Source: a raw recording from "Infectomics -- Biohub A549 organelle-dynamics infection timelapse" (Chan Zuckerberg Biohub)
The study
Live A549 human lung adenocarcinoma cells carrying fluorescent reporters are imaged in 3D over time on Mantis, a label-free and light-sheet microscope, with and without virus. The collection records organelle dynamics during infection. For this marker there are 16 Zika fields (well B3) and 4 uninfected fields (well A3); fields of one well may overlap and are not independent replicates.

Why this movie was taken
It is one Zika field (MOI 5, well B3), not chosen for what it shows. Left: fluorescence, green = TOMM20 (mitochondria; inferred, as the archive labels the well G3BP1), magenta = pAL17, a viral infection reporter. From general knowledge, not the record, such sensors are ER-anchored and are designed to move to the nucleus when cut by the viral protease. Right: label-free phase of the same field, one plane. 67 frames, 30 min apart, from 3 h to 36 h after infection (first-frame time taken from the archive's 'hours post perturbation'); 0.227 µm per pixel. Fluorescence is a projection that may miss part of the cells' depth, shown with gamma 0.7 and fixed contrast; bright parts can saturate. Bleaching, drift and focus are uncorrected.

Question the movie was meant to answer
Do the reporter's location and brightness, the mitochondria and the cells' shape change over the recording, and if so when and in which cells?

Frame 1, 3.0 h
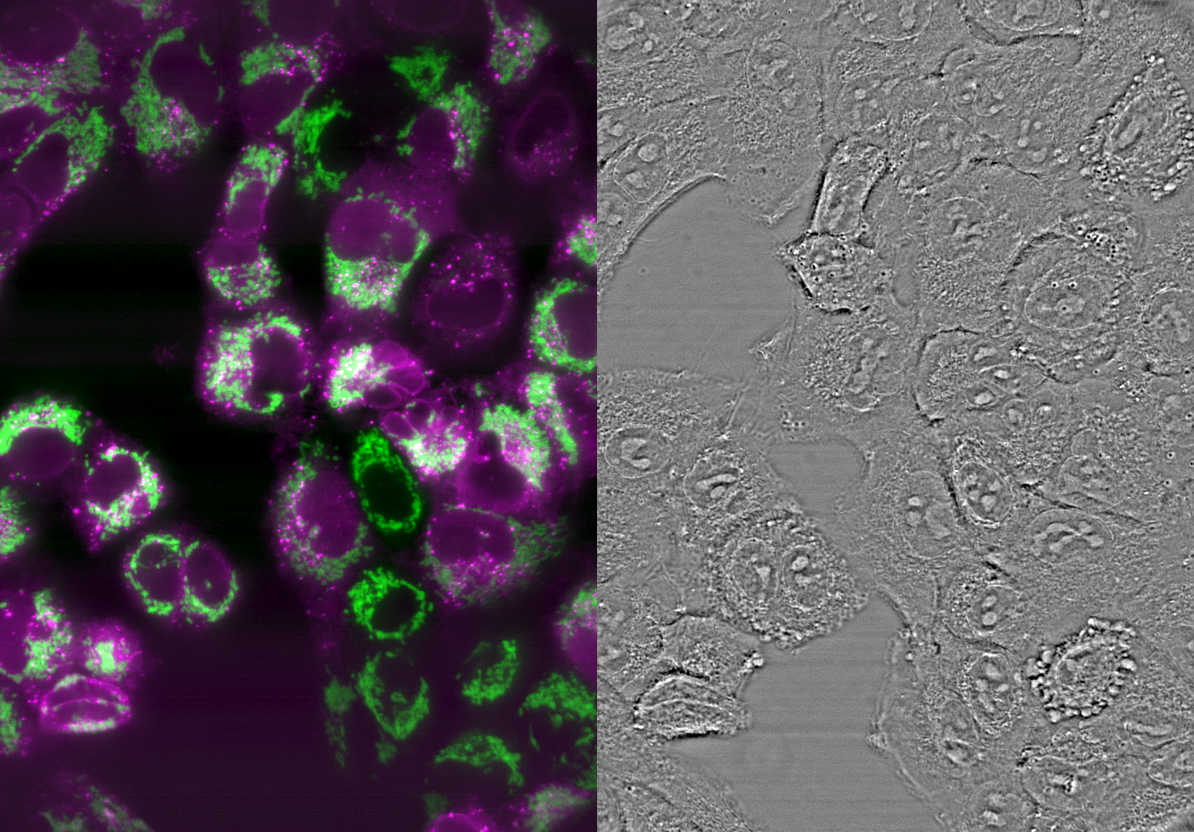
These A549 cells are lung epithelial cells growing as a spread sheet with open gaps, and they are three hours into exposure to Zika virus. Zika enters by endocytosis and has its RNA translated at the ER into one polyprotein, which the viral NS2B-NS3 protease helps cut. The pAL17 reporter probably exploits that step: held at the ER until cleaved, its fluorescent part should then enter the nucleus. TOMM20 marks the mitochondrial outer membrane, so the movie can relate protease activity to mitochondrial organisation and cell survival.

For now most cells look intact, with flat bodies, smooth nuclear outlines and distinct nucleoli in phase. Their mitochondria form dense threads and granules packed around or to one side of the nucleus. Reporter level varies widely, and a few cells with clear mitochondria show almost none, so they could be infected without reporting it. Expressing cells carry pAL17 at the nuclear rim, in cytoplasmic puncta and as haze over many nuclei. At this early hour that haze is more likely baseline leakage, or ER above and below the nucleus in projection, than cleavage; later change within each cell is the better test. A few cells already have beaded or blebbed margins, including one enclosing two nuclei, perhaps from stress unrelated to viral replication.

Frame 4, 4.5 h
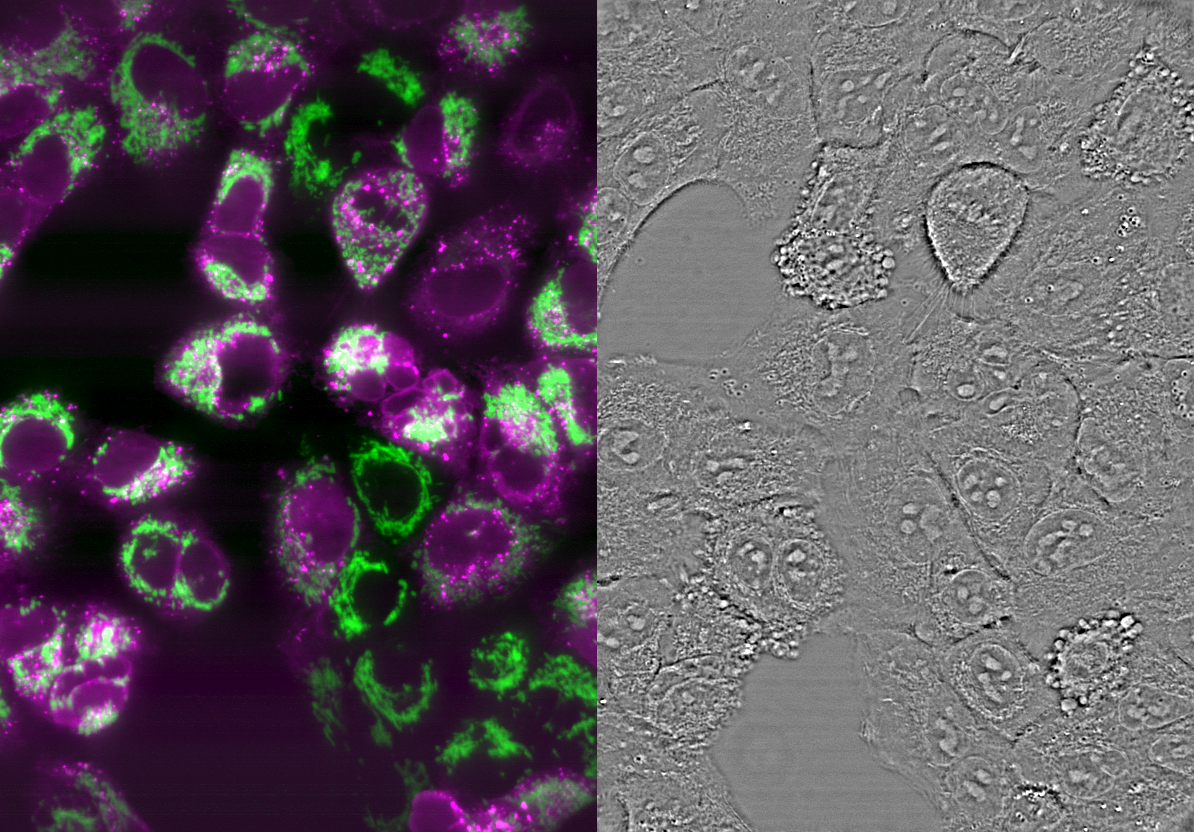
One cell in the upper sheet, separated from the upper gap by two stacked cells, has entered mitosis. It was still spread at 4.0 h with a distinct nucleus, but by 4.5 h it has rounded into a teardrop anchored by fine retraction fibres, with a band across its middle in phase that is probably the metaphase plate. Its mitochondria have dispersed through the cytoplasm, and the nuclear pAL17 haze has lost its boundary, as expected once the nuclear envelope breaks down; this redistribution is not evidence of protease cleavage.

Elsewhere the sheet remains motile. Cells have spread over the small central gap, and one reporter-poor cell has broadened, opening its compact mitochondria into a looser, threadlike network. The two stacked cells that border the upper gap began blebbing around 4.0 h and are heavily beaded by 4.5 h. Their nuclei and mitochondria remain distinct, so this probably reflects cortical contraction or stress, not yet death. No interphase cell shows a clear, lasting nuclear gain of pAL17, so protease activity is not yet detectable.

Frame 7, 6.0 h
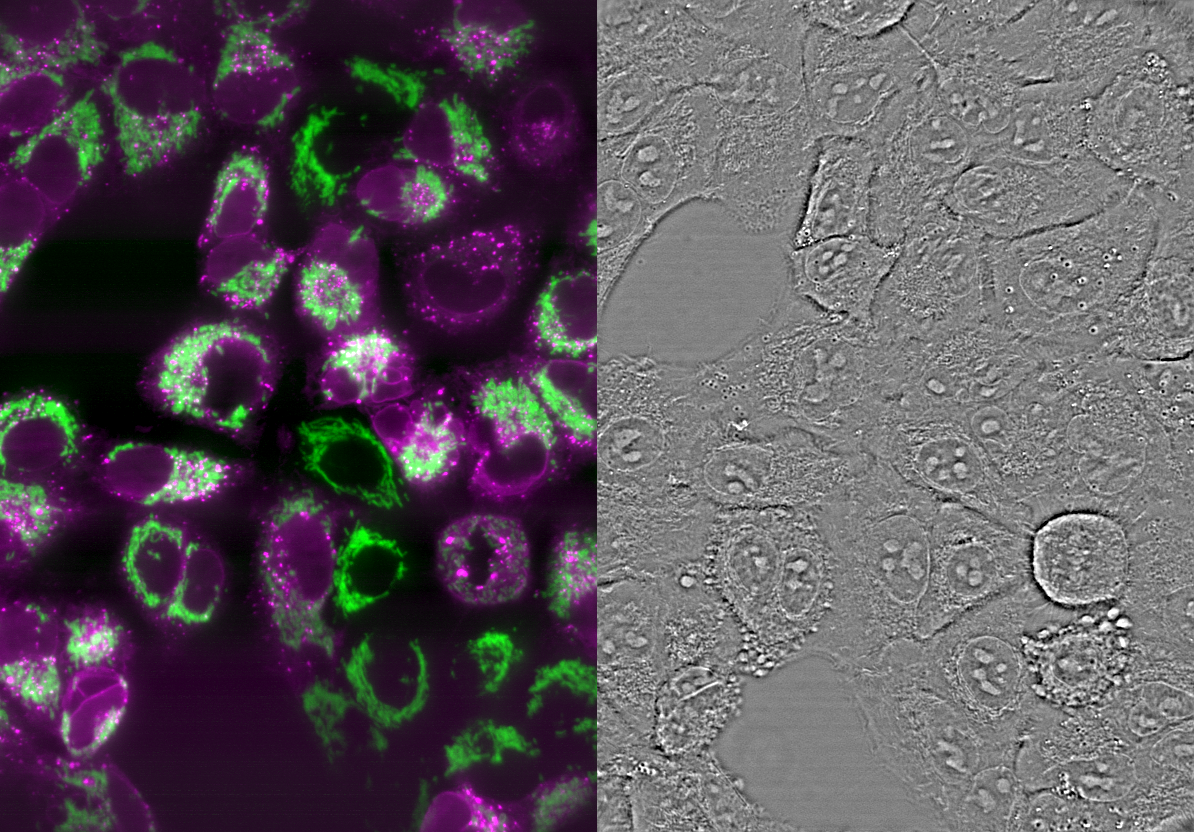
The mitotic cell has completed division, confirming that its midline band was a metaphase plate. It was two rounded daughters by 5.0 h; by 5.5 h both were flattening and had re-formed nuclei, and their mitochondria now cluster beside those nuclei. pAL17 haze again fills the daughter nuclei, suggesting that part of the haze is a soluble pool re-imported after the envelope closes, rather than only ER lying above and below. This refilling needs no viral protease.

A second cell, in the lower part of the sheet, has entered mitosis: its nuclear outline broke down by 5.5 h as pAL17 puncta gathered centrally, and by 6.0 h it is round, with a central zone, probably condensed chromosomes, excluding reporter and mitochondria.

The two blebbing cells beside the gap smoothed by 5.5 h, supporting reversible cortical contraction; another cell, beside the newly rounded one, still blebs heavily. Interphase cells show no clear nuclear gain of pAL17.

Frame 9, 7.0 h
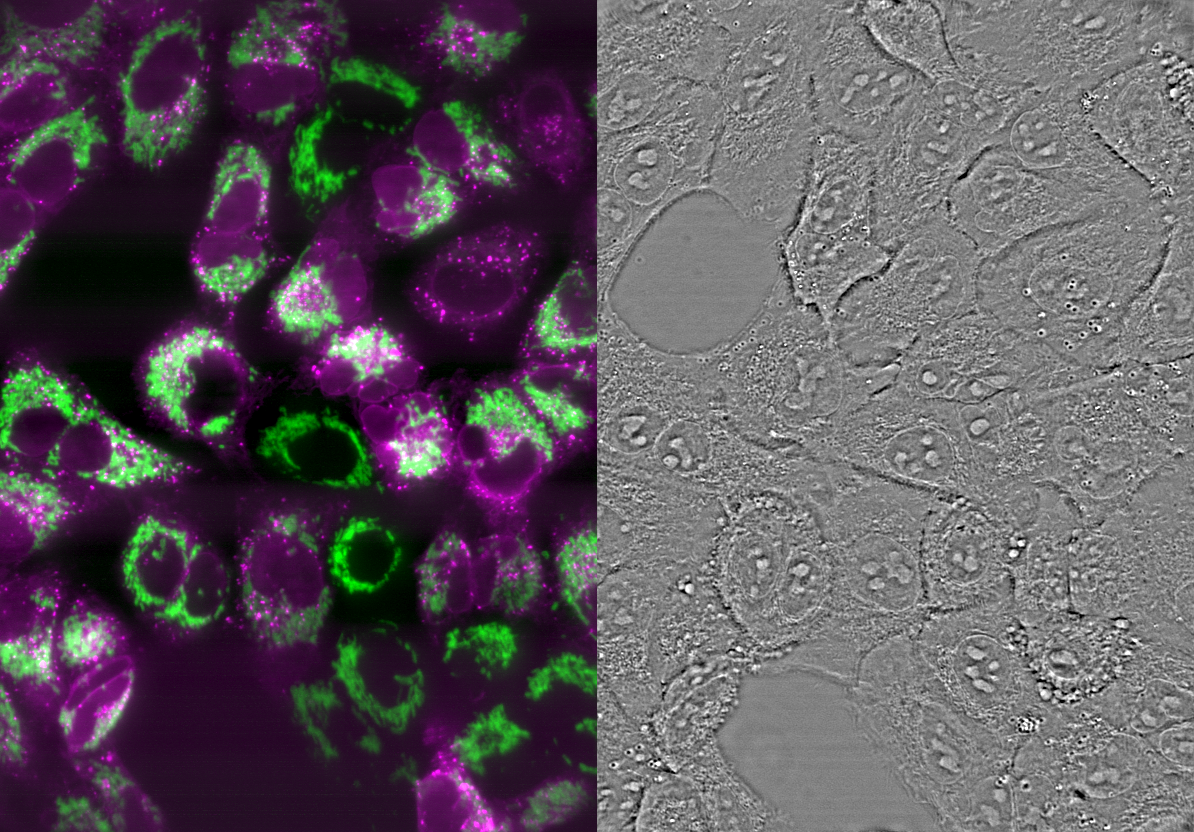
The second mitotic cell has divided: it was two rounded daughters by 6.5 h, and by 7.0 h both had flattened back into the sheet, with mitochondria redistributed around their re-forming nuclear regions. pAL17 puncta clustered in each daughter at 6.5 h, then dispersed, leaving a paler haze. Like the first division, this shows reporter relocating with the cell cycle, with no need for viral protease.

Next to these daughters, a reporter-poor cell has drawn its mitochondria from a loose, angular network into a tight perinuclear ring while its margin became beaded. Its nucleus and nucleoli stay distinct, so cortical contraction is more likely than death, though early mitotic rounding is possible. The cell below the daughters still blebs, but less heavily.

Two cells on the left have drawn together until their mitochondria abut; migration explains this, and fusion cannot be judged. No interphase nucleus clearly gains pAL17: one looks more exposed because its mitochondria shifted aside. Protease activity remains undetected.

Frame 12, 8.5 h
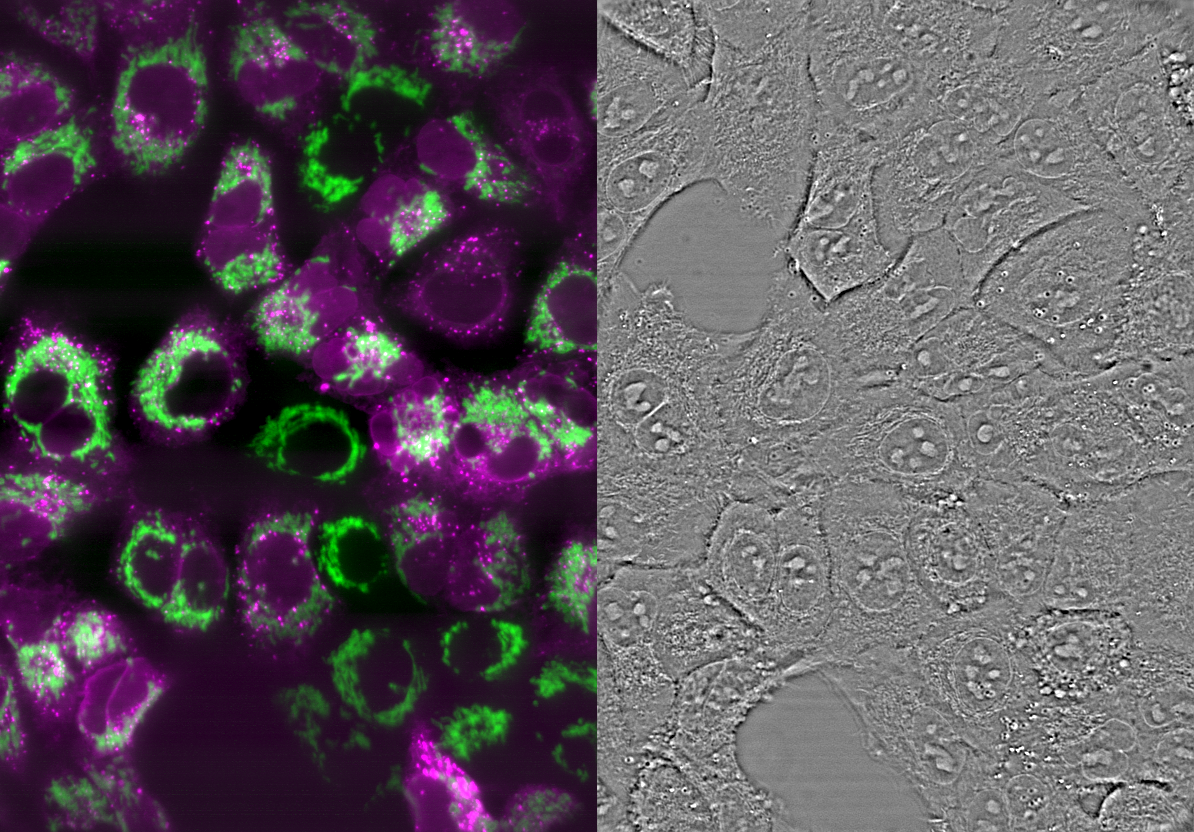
Contraction and migration still account for most of the change. The reporter-poor cell beside the second pair of daughters stayed beaded through 8.0 h, then smoothed partly by 8.5 h. It kept a distinct nucleus and a mitochondrial ring, which makes the early mitotic rounding I considered unlikely. Its blebbing reporter-poor neighbour remains beaded, yet its compact mitochondria have opened into a ring around the nucleus, so they are being repositioned rather than lost.

On the left, the mitochondrion-filled tail beside two abutting nuclei retracted by 8.0 h, and mitochondria now surround both nuclei. One binucleate cell or two tightly apposed cells could look like this. Cells bordering the upper gap are extending irregular edges into it, narrowing the space.

pAL17 puncta have gathered beside the nucleus in one upper-left cell, perhaps through ER or vesicle trafficking. Its nucleus looks clearer as mitochondria rearrange around it, but no interphase nucleus shows a convincing gain, so viral protease activity remains undetected.

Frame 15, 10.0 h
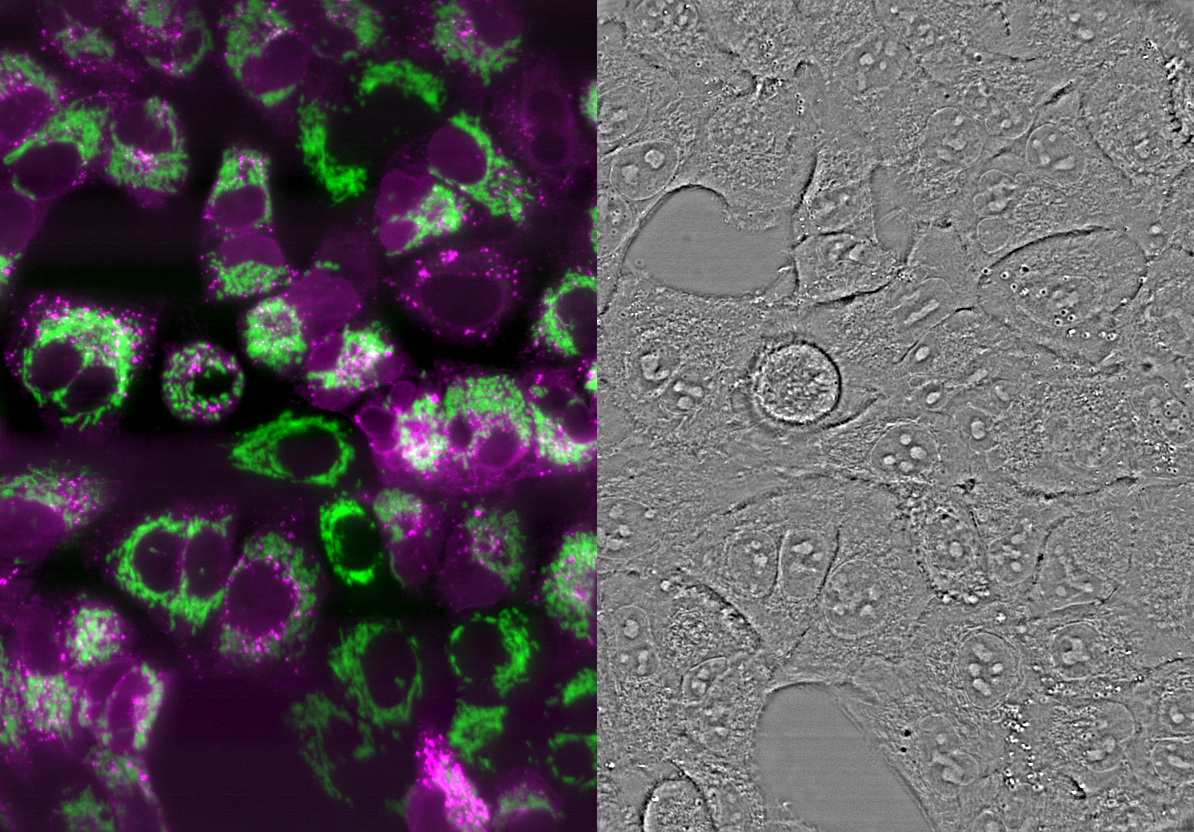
Two divisions are under way, one of them already complete. The upper-left cell whose pAL17 puncta had gathered was in mitosis: by 9.0 h its nuclear boundary was gone, condensed chromosomes showed in phase, and it had pulled back from the upper gap on retraction fibres. At 9.5 h two chromosome plates stood apart along its long axis, and by 10.0 h two flat daughters had re-formed nuclei. The lower daughter's nucleus is rimmed and only about as bright in pAL17 as its cytoplasm, with puncta beside it.

The cell with a mitochondrial crescent in the left-centre kept a distinct nucleus at 9.0 h, drew in to a triangle anchored at its corners by 9.5 h, and is a phase-bright sphere by 10.0 h. Its mitochondria have become scattered granules intermixed with pAL17 puncta around an empty centre, probably condensed chromosomes. In other cells, Drp1-driven fission breaks up mitochondria before division so that both daughters inherit some; that probably applies here, and infection need not be invoked.

A neighbour beside the gap blebbed briefly and smoothed by 9.5 h, and the lower reporter-poor blebbing cell has also smoothed. No interphase nucleus clearly gains pAL17.

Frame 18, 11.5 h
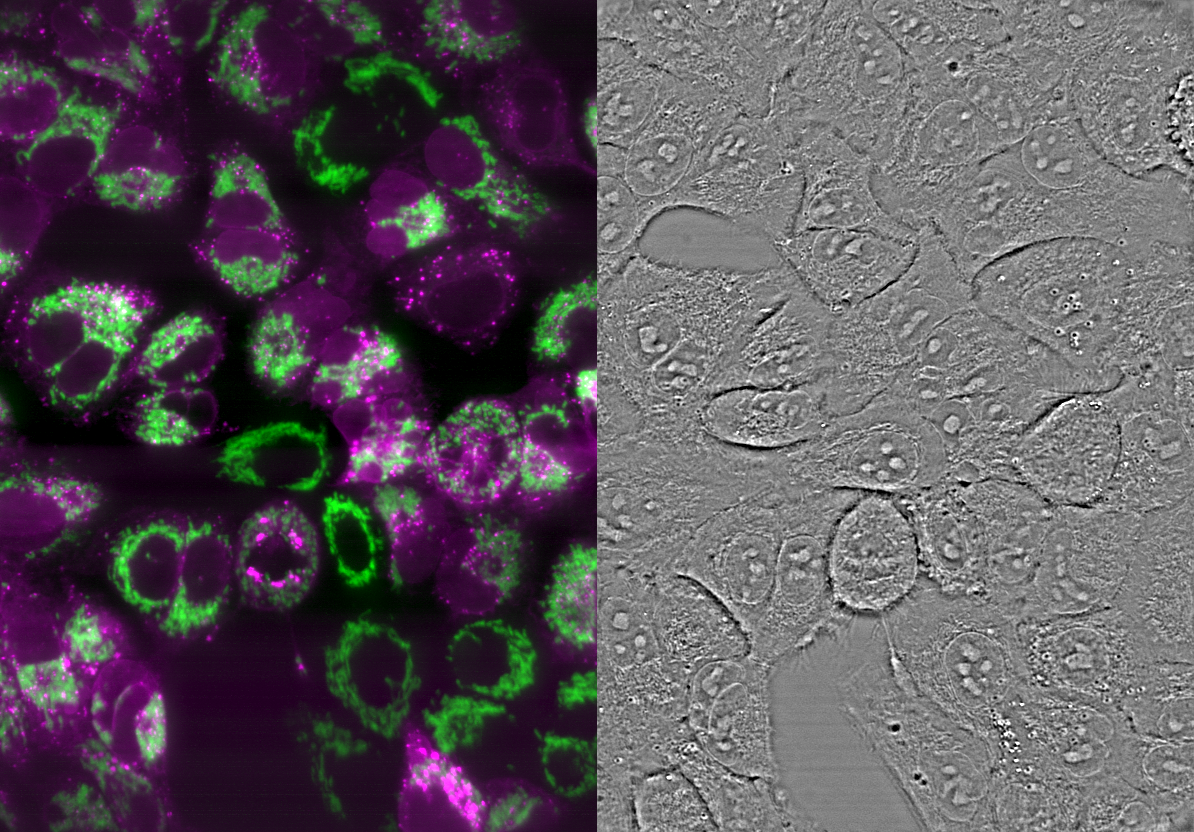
Cell division still drives the clearest reporter changes, but it does not always fill daughter nuclei. The crescent cell finished dividing: it was two rounded daughters by 10.5 h, and by 11.5 h both had flattened, with mitochondria gathered to one side. Their nuclei have re-formed with a bright pAL17 rim but stay darker inside than their cytoplasm, as the mother's nucleus was before division. This lineage probably holds little soluble reporter, so it will be a cleaner test of cleavage than cells whose nuclei refill with haze.

The pAL17-expressing cell beside the abutting nuclei has now entered mitosis. Its nuclear boundary was lost by 11.0 h as puncta moved inward and it pulled back, leaving a tail toward the large gap; by 11.5 h it is round. Its puncta form clusters on opposite sides of a reporter-poor centre crossed by a phase band, probably the metaphase plate. The clusters may be membrane compartments carried to the spindle poles by dynein, rather than cleaved reporter. A fifth cell, to its right in the crowded centre, has rounded with mitochondria and puncta scattered throughout, probably also mitotic.

Neighbouring cells have further narrowed the upper gap. No interphase nucleus clearly gains pAL17, so protease activity remains undetected.

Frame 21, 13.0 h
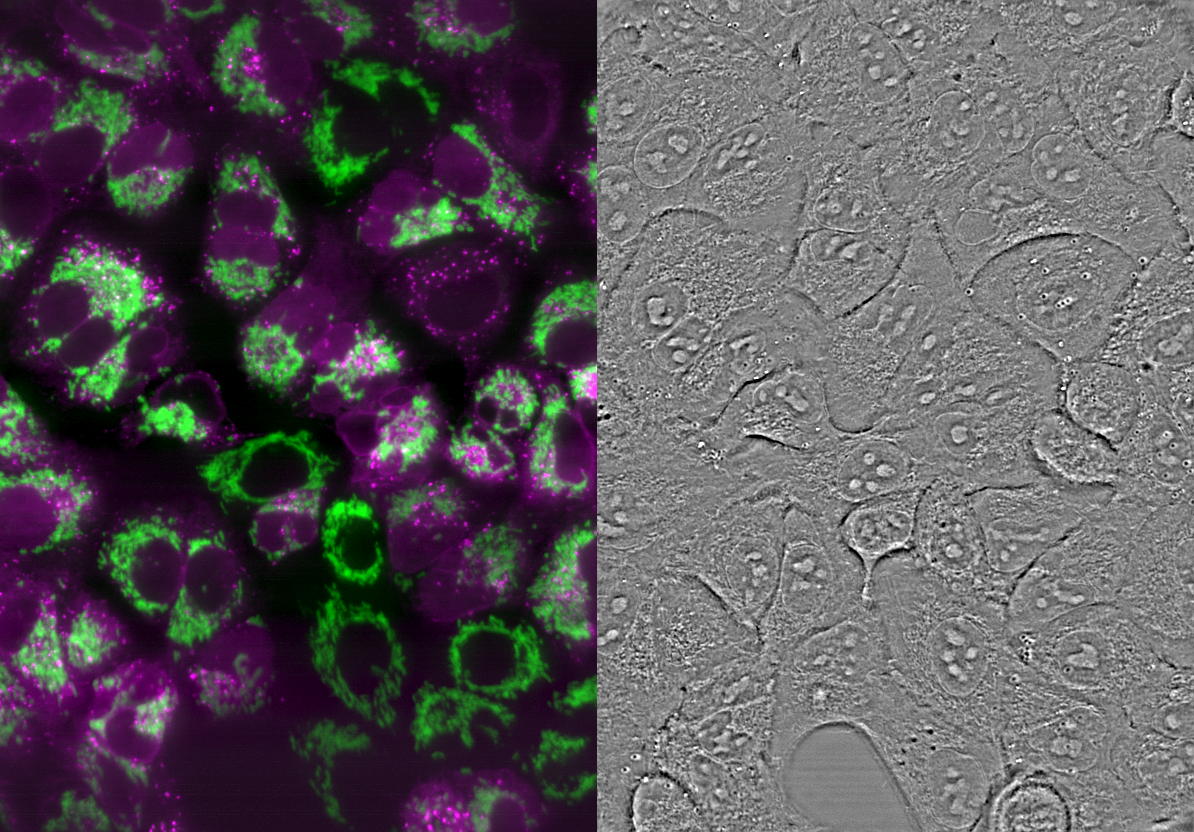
Two divisions have finished, and a third has probably begun. The cell with the metaphase band had split by 12.0 h along the axis joining its two pAL17 clusters, which supports those clusters lying at the spindle poles. The daughter facing the large gap was flattening into it by 12.5 h. Its sister stays small and compact on a retraction tail, with reporter haze back in an apparently two-lobed nucleus and puncta in the cleft. The fifth rounded cell was indeed mitotic: it became a sphere with a midline band by 12.0 h and two daughters by 12.5 h, whose mitochondria now surround re-forming nuclei. A bright pAL17-expressing cell at the lower edge of the sheet rounded by 12.0 h and remains spherical, probably in mitosis.

Neighbours have closed the upper gap by spreading, and the large gap is shrinking the same way. One daughter of the third division has contracted, clumping its mitochondria beside its nucleus. The sheet still proliferates and moves without a convincing interphase nuclear gain of pAL17, so protease activity remains undetected at 13 h.

